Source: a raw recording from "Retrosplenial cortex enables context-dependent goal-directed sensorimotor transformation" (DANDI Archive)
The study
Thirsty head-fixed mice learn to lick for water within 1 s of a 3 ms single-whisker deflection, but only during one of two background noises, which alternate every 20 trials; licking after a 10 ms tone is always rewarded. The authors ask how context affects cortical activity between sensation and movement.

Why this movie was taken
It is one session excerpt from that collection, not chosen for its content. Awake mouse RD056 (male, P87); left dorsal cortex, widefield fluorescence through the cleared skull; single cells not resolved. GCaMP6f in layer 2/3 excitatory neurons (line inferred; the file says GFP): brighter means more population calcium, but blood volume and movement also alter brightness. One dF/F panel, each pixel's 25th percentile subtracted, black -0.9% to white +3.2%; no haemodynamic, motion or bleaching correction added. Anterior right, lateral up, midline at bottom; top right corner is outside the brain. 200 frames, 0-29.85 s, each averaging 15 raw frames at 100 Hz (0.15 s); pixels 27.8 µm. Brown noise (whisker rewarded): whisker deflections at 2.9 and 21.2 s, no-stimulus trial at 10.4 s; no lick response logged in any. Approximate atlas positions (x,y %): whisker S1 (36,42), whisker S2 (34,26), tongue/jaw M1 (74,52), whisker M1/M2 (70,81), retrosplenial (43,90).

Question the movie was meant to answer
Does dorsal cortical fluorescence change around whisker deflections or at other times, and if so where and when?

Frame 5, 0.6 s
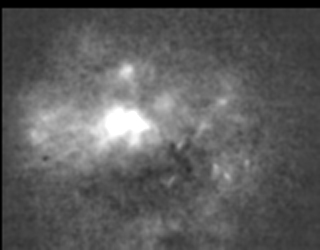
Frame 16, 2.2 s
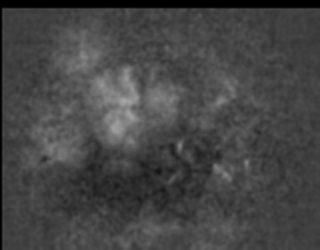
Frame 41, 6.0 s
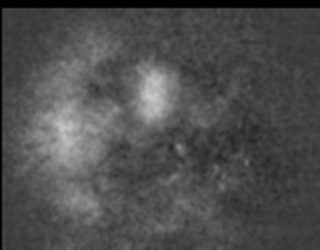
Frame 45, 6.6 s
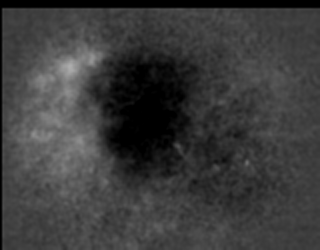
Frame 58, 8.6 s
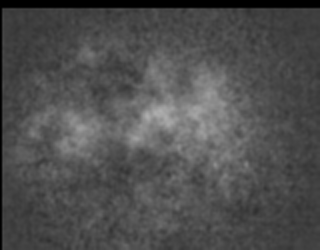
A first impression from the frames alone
One small cortical node recurs as burst core, response site and last surviving active patch. Seen: nearly the same spot is the core of the 0.6 s burst and the 16.2-17.0 s episode. It is the faint survivor at 17.9 s, the medial focus after the deflection at 21.3 s, an island at 22.9 and 23.9 s, the saturated focus at 25.5 s and the only clear remnant at 28.1 s. The notes treat these as separate events. Inference: it may be a highly excitable hub, or the true column of the stimulated whisker, with the atlas point slightly off. If it is that column, spontaneous and evoked activity share one local circuit, perhaps primed by training.

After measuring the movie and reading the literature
Spontaneous bursts cluster near the trained whisker's site
In one half-minute recording from one mouse, the sharpest flashes of cortical activity kept returning to a zone about two-thirds of a millimetre wide that overlaps the place responding to its one untrimmed whisker, but about half of the events lay to one side of that place and the zone did not dominate a second session.

What could not be tested comes first: there is no whisker video, no session-wide evoked map and no untrained or untrimmed mouse, so whisking, the exact C2 column, excitability and training are all open.

The first reader noticed that one patch near the medial side of whisker S1 keeps returning. In this clip it does. The sharpest focus falls there in 47 of 200 frames, ten runs, three times the next site. That exceeds surrogate movies with smoothed variance, but surrogates keeping each pixel's variance recur there just as often. The finding is therefore a zone of largest local fluctuation, not a special rhythm of return. It leads in none of the 50 frames from 7.5 to 15 s.

It is not one small node. The listed foci span about 0.65 mm, with a lateral part seen at 0.6 and 21.3 s and a medial part that supplies the 25.5 s flash and 28.1 s remnant. Strong events are tighter than elsewhere, weaker ones are not. The focus drifted medially in 5 of 6 runs here but 4 of 7 in the second session. The 22.9 s island is better read as tissue between darkened vessels.

The reader's second idea, that this is the stimulated whisker's column with the atlas point slightly off, fares best. Five deflections from two vessel-aligned sessions peak at (36,49)%, about 0.45 mm medial to the atlas point. Random averages rarely peak there as strongly (0.2%), and the second session alone rises there (p=0.0015) while two no-stimulus trials do not. Yet dropping the 21.2 s trial moves the sharpest peak to S2, and the second session alone peaks about 0.4 mm away. Only 6 of 13 non-evoked events lie within 0.3 mm of the evoked peak. So the bursts overlap the C2 site rather than coincide with it, and a medial neighbour is likely to contribute.

Every whisker but C2 was trimmed, so activity in C2 cortex during whisking would be expected; this is inference. The hub idea has no direct support: dominance repeats in 0 of 5 other movies, partially in the same mouse. GFP mice (2 of 2) lack the focus. Optical gain may contribute. Excerpting a half minute may itself have made the site look dominant.

The source paper does not, in passages read, map bursts. That spontaneous events repeat a mouse's own C2-evoked pattern is known (PMC7026117). This is a modest single-mouse instance of it.

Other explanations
1) Two neighbours: A = C2 column, B = another barrel row, barrel-field border or anterior parietal cortex. For: B-only events at 25.5 and 28.1 s. Against: A and B overlap within the blur of the signal, and B also rises after deflection (1.04%). Not excluded; 0.25, partly compatible with the best explanation.
2) Hyperexcitable or training-primed hub. Untested; against: no lead from 7.5-15 s or in the other session. About 0.05-0.1.
3) Optical gain (clear patch between vessels, uneven F0/expression). For: full-variance surrogates match the recurrence and B's variance is high in both RD056 sessions. Against: dominance differs between registered sessions and the random-time averages seldom peak there. 0.15 as main cause; may contribute.
4) Blood or motion. Explains the 22.9 s islands and static vessel-edge peaks at (13,60), (67,41), (70,67)%. Against for the main bursts: 1-3% rises of under 3 s, no such focus in 2 of 2 GFP mice. Below 0.05.

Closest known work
PMC7026117 (McGirr 2020; opened in passages) is nearest: spontaneous events matching each mouse's own C2-evoked template recur in barrel cortex, with animal-to-animal frequency, also in quiet wakefulness. Differs: voltage dye, stress model, no task, no tracking of burst-core position. Left as new: only the position of burst cores relative to the evoked peak in one trained, single-whisker mouse.
PMC5174115 (McVea 2016 review; opened in passages): spontaneous slow-wave activity resembles evoked maps, after Mohajerani 2013. Differs: mostly anaesthesia or sleep.
PMC8285666 (Esmaeili 2021; opened in passages): C2 task, focal evoked wS1/wS2 in wide-field imaging. Differs: trial averages.
PMC13313688 (source; opened in passages): see above.
PMC2860223 (abstract opening only): trimming all but two whiskers in rat raises evoked responses to the intact ones; no spontaneous hubs.

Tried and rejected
Fixed 12-px window scatter: window sets the answer, and edge peaks contaminated other movies. First surrogate run returned nothing, repeated in a check. Recurrence beyond local variance: rejected by full-variance surrogates. Scatter with unmatched thresholds: replaced by a check. Consistent medial drift as a property of the site: not repeated. Between-session shift as cause of mismatch: rejected (1 px). Bleaching: cannot make flashes under 3 s (inference). Averaging and display: 0.15 s averaging blurs propagation and clips at +3.2% hide exact peaks in bright frames; the 25th-percentile baseline is constant per pixel and cannot create moving foci; choosing a 30 s excerpt can make one site look dominant, as the second session suggests.

